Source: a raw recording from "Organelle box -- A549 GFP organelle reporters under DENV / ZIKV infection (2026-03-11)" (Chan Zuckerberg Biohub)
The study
Live A549 human lung adenocarcinoma cells, each well carrying one GFP-tagged organelle marker, were imaged in 3D every 6 h on a spinning-disk confocal, in two uninfected wells, a Dengue-virus well and a Zika-virus well. The collection allows organelle reporters to be compared across these conditions.

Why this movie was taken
It is one uninfected control field (well A1) of the MAP1LC3B set, which has 18 control, 9 Dengue and 9 Zika fields. It was not chosen for what it shows and may be uneventful. Left: GFP-tagged MAP1LC3B, a marker for autophagosomes, as a maximum projection that may not span the full cell depth (gamma 0.7, fixed contrast; the brightest parts can saturate). Right: label-free phase of the same field, one plane, reconstructed from brightfield. 0.353 µm per pixel. Only 4 frames, at 0, 6, 12 and 18 h after the first; in infected wells filming began a few hours after virus was added. Cells can move, divide or detach unseen between frames. No bleaching, drift or focus correction was added. No channel shows nuclei or infection. Fields of one well may overlap and are not independent replicates.

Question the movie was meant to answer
In uninfected cells, how are the GFP-MAP1LC3B signal and the cells' number, shape and arrangement at each time point, and do they change over 18 h?

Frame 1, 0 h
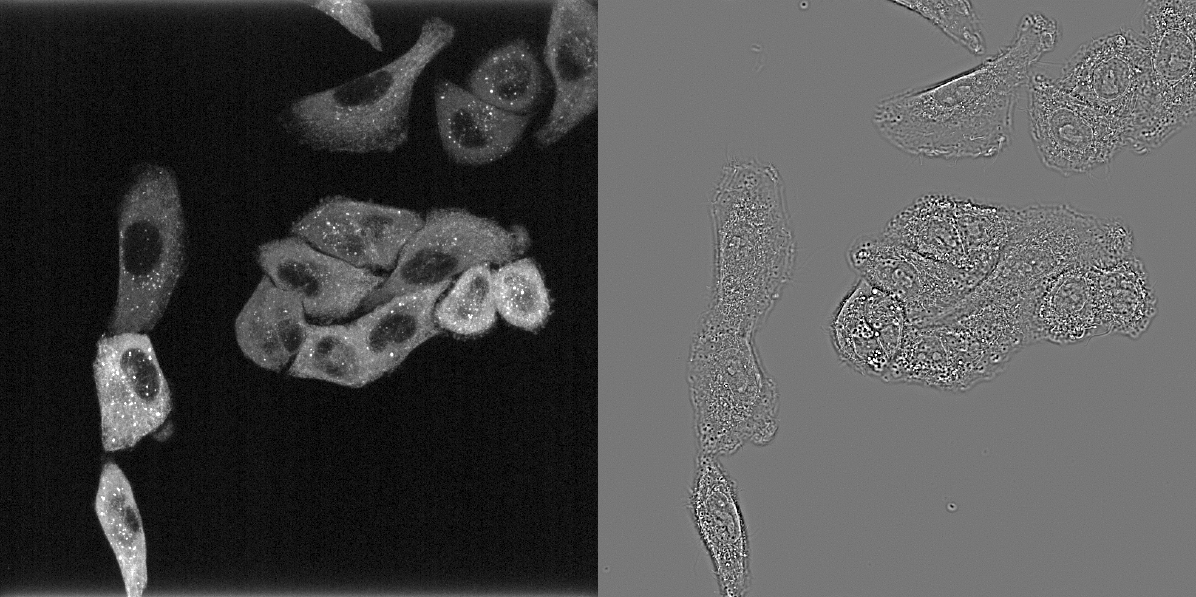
These A549 cells are running what looks like ordinary basal autophagy. LC3B exists in two pools: an unconjugated form dispersed through the cytosol, and a lipidated form anchored in autophagosome membranes, which enclose cytoplasm and deliver it to lysosomes. Both appear here. Every cell has diffuse GFP-MAP1LC3B, with the nucleus as a dimmer oval, and most carry scattered bright puncta, often beside or apparently over the nucleus, where the projection stacks signal from different depths. The puncta are probably autophagosomes, though some could be reporter aggregates. Their number reflects formation minus clearance, and GFP tends to be quenched in acidic lysosomes, so one frame cannot give flux.

Roughly sixteen cells occupy the field: a compact island, a chain of three, and a looser group, with much bare substrate between them. Most are flat and well spread, and one has a broad, fan-like edge that suggests motility. Diffuse signal varies between neighbours, probably from unequal expression or cell thickness. The island's two smallest, brightest cells lie side by side and may be recent daughters, although no division was seen.

Without virus, the series tests how far growth, movement and culture time alone alter LC3B and cell arrangement over 18 h.

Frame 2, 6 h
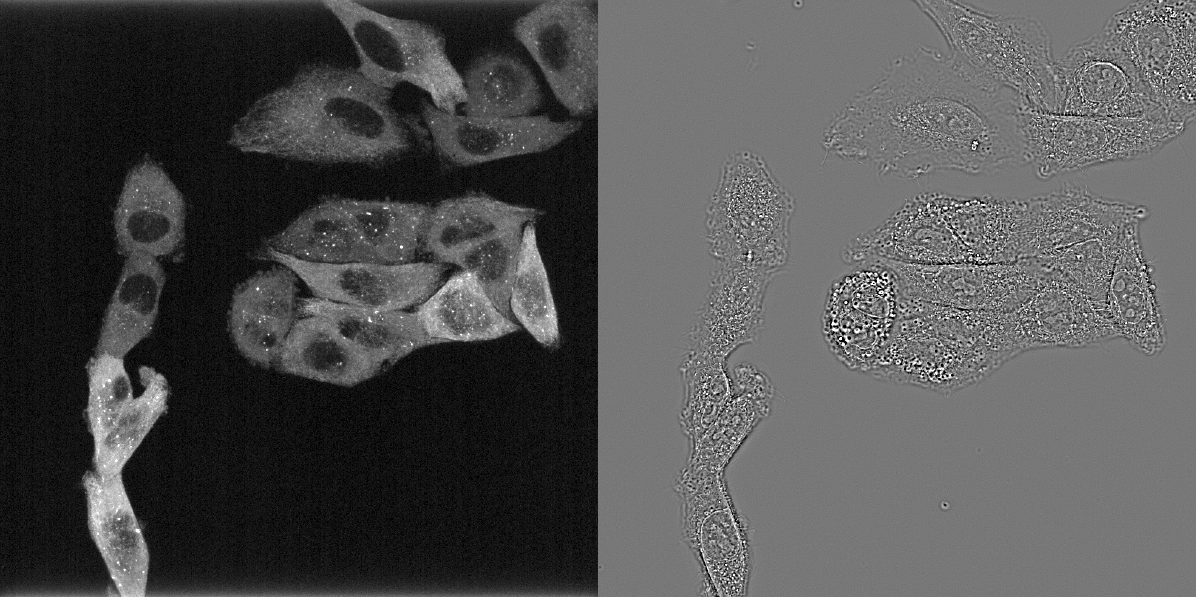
These cells kept proliferating and moving while basal autophagy continued. The chain of three now has about five nuclei. Two similarly dim cells have replaced its upper cell, and the bright cell below is now a forked pair of bodies, so both probably divided between frames, each daughter inheriting a share of its parent's reporter. At the island's upper edge, a dim cell that had one nucleus now has two with a curved border between them in phase, which favours a third division over a binucleate cell.

The small bright pair has moved apart and flattened, one into a triangle and the other into a spindle. That fits daughters re-adhering after mitosis, though ordinary migration could do the same. The fan-edged cell has advanced in the direction of its fan and drawn in its tail, supporting the motility reading, and a cell has moved further in from the field edge.

LC3B puncta persist but are fewer per cell area than at 0 h, by about a third, while diffuse LC3B is steady. The island's outermost body, already vesicular at 0 h, has rounded and is now packed with vacuoles or lipid droplets. It shows two nuclear outlines, so it may be two stacked cells. Its LC3B is not conspicuously higher.

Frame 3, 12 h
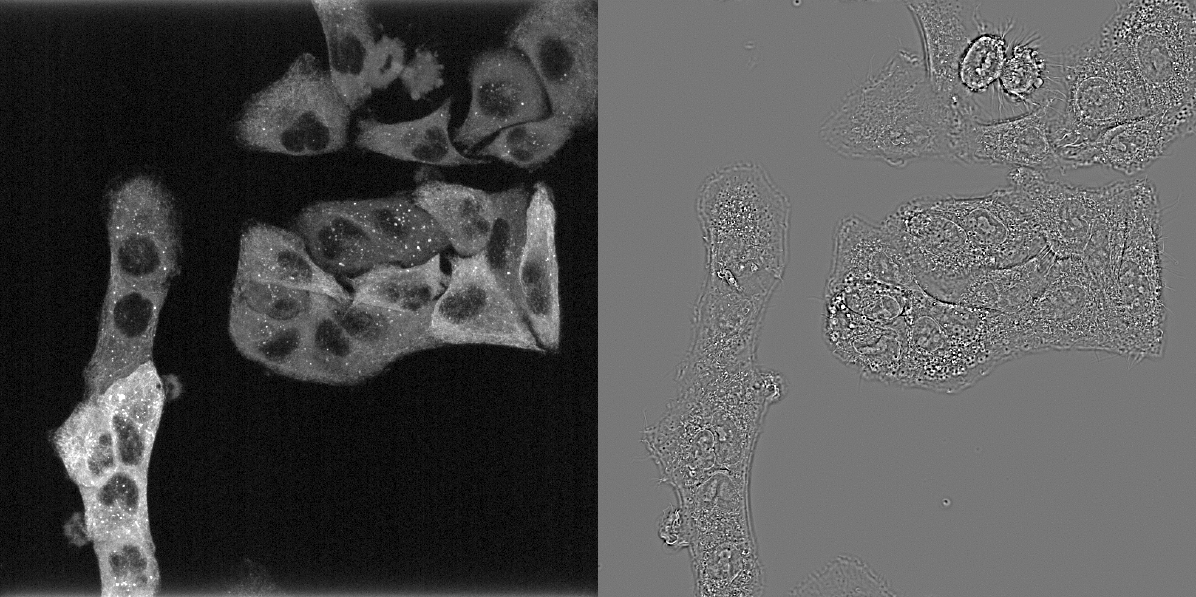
These cells continue to divide and re-spread, with about twenty-six nuclei against twenty-one at 6 h and no field-wide rise in LC3B. In the upper group, two small cells lie side by side, rounded and fringed by fine fibres in phase. One holds a narrow bar about 7 µm long that excludes LC3B and lies across the line joining the pair, as a plate of condensed chromatin would. This favours a pair late in division still held by retraction fibres, although the second is knobbly and shows no bar, so blebbing or early death remains possible. Their diffuse LC3B is only slightly below their neighbours', yet they have almost no puncta. Autophagosome formation is repressed in mitosis in other cells (PMC7138195), which would fit, but puncta above the projection could also be missed.

In the chain, the forked daughters have flattened into broad, closely apposed cells, supporting the earlier division reading. The bright lower part now has four nuclei, one more than before, from division or entry at the edge. Small dim lobes on its flanks could be blebs or cell fragments.

The island's middle cell is replaced by two similarly bright cells, probably daughters. The rounded vesicular body has resolved into a dim oval cell and a flatter neighbour with its own nucleus. The vesicles now lie mostly around the oval rather than in it, so the oval may be the second of two stacked cells; one projection cannot show whether it is engulfed or only overlapped. The brightest cells still show many puncta, so unequal reporter expression continues to complicate comparison.

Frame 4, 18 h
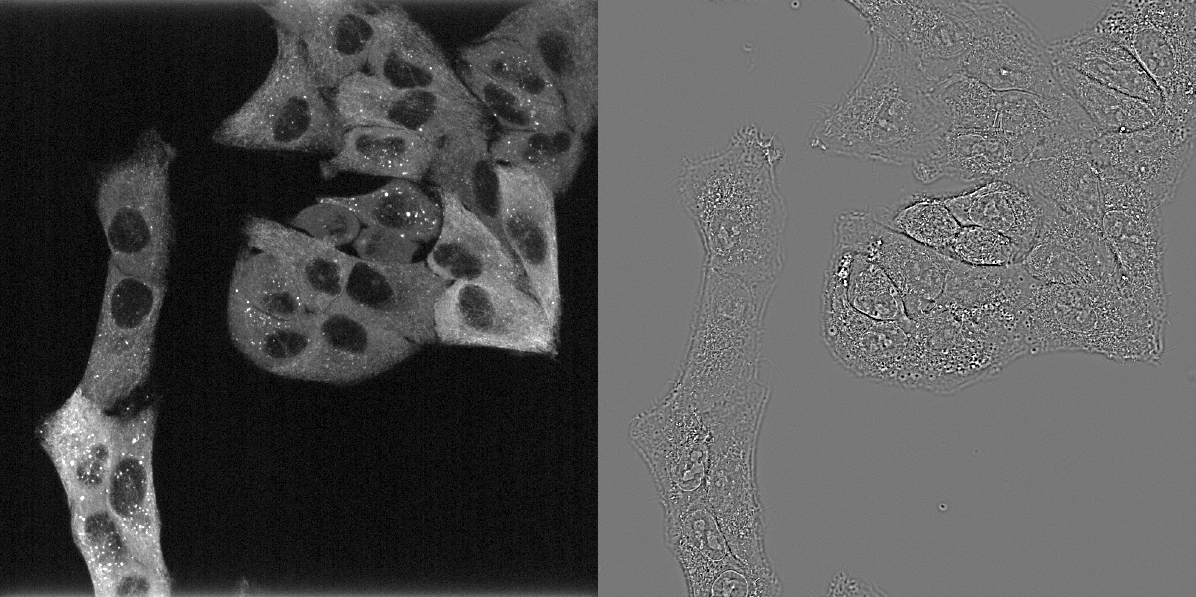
These A549 cells have joined into a more continuous sheet while basal autophagy continues. The gap between the upper group and the island's right side, already only about 5 µm at its narrowest, has closed from both sides: upper cells spread down, and a dim island cell with a long nucleus appears to have shifted some 20 µm up into the space. Nuclei now number in the high twenties, only slightly more than at 12 h. The rounded, fibre-fringed pair is gone and flat cells with intact nuclei occupy its area, favouring mitotic exit over death, though detachment is possible.

The island's dim upper region, which held two nuclei, is now three compact cells. Two are smooth and nearly puncta-free, perhaps recent daughters; their neighbour holds most of the bright LC3B puncta. Coarse puncta were present in this region from 0 h, so this looks more like an existing population now concentrated in one cell than a new field-wide response, though local formation or slower clearance could contribute. The partly enclosed oval cell retains a nucleus, so it shows no clear breakdown, and more puncta than before cluster along one side of it.

The chain's dim cells have elongated, and the flank lobes have disappeared. Counted per cell area, puncta stay close to the 6 and 12 h values and below the 0 h value. Uninfected growth therefore changes cell number and arrangement here, while uneven LC3B between neighbours was present from the start.

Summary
These uninfected A549 cells maintain basal autophagy while proliferating and migrating. Cytosolic LC3B gives the diffuse signal. Lipidated LC3B marks autophagosomes, the probable source of most puncta, although reporter aggregates could contribute. At 0 h, about sixteen cells form an island, a chain and a looser group. By 6 h, the chain has gained nuclei, the small bright pair has spread, and the fan-edged cell has advanced. At 12 h, a rounded, fibre-fringed pair, one with a chromatin-like bar, fits late mitosis; the island's middle cell is replaced by two similar cells, and an oval cell is partly enclosed by a neighbour. By 18 h, the rounded pair is gone, flat cells occupy its area, and the upper group and island have joined. Nuclei rise from about 17 to the high twenties, mostly by 12 h, through probable divisions and entry at the edges. Puncta persist throughout, dense in some cells and sparse in others, with no field-wide increase. Autophagic flux remains unknown because puncta reflect both formation and clearance.

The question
The movie answers this partly. All four frames show diffuse LC3B, dimmer nuclei and puncta that vary between cells. Diffuse LC3B stays nearly level. Counted puncta number about 28, 19, 22 and 20 per 1000 µm² of cell at 0, 6, 12 and 18 h, so they do not rise and are highest at the start; three other control fields likewise show no rise. Crowded or dim puncta are undercounted, and entering cells and unequal expression could hide a modest change. Between 12 and 18 h puncta increase around the oval cell and in the upper group, the latter not above its 0 h level. Number and arrangement change more clearly: marked nuclei go from about 17 to 21, 26 and 28, cell cover grows from about 26% to 41% of the field, cells repeatedly reshape, and two groups merge between 12 and 18 h. Six-hour gaps leave divisions and lineages inferred. This single field, from one of two uninfected wells, cannot represent all controls.

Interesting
1. One cell in the island's compact trio holds most of its bright LC3B puncta at 18 h, while its two neighbours are nearly free of them. The dim region they occupy carried coarse puncta from 0 h. The smooth cells may be recent daughters, since autophagosome formation is repressed during mitosis and restored afterwards in other cells (PMC7138195), or turnover may differ locally, or reporter may aggregate. The contrast is clear, its cause uncertain. Frequent imaging would show whether they had just divided; bafilomycin, a tandem RFP-GFP reporter and a lipidation-defective LC3B control could separate the rest.

2. The island's oval cell is partly enclosed at 12 and 18 h, with puncta along one side and its nucleus retained. It emerged from a rounded vesicular body that already showed two nuclear outlines at 6 h, and the vesicles lie mostly outside it at 12 h. It could be one of two overlapping cells or undergoing cell-in-cell invasion (entosis), where LC3 can be lipidated on the enclosing single membrane in other systems (PMC5813257). Confidence in engulfment is low. Membrane-labelled 3D imaging every few minutes, with ROCK inhibition, would test it.

3. Several island nuclei at 12 and 18 h share a smooth LC3B expanse without obvious borders. Failed cytokinesis or fusion could produce multinucleate cells, but similar expression and overlap could hide boundaries, and a faint line beside one nucleus at 18 h hints at one. Confidence is low. Membrane and DNA labels with frequent imaging would decide.

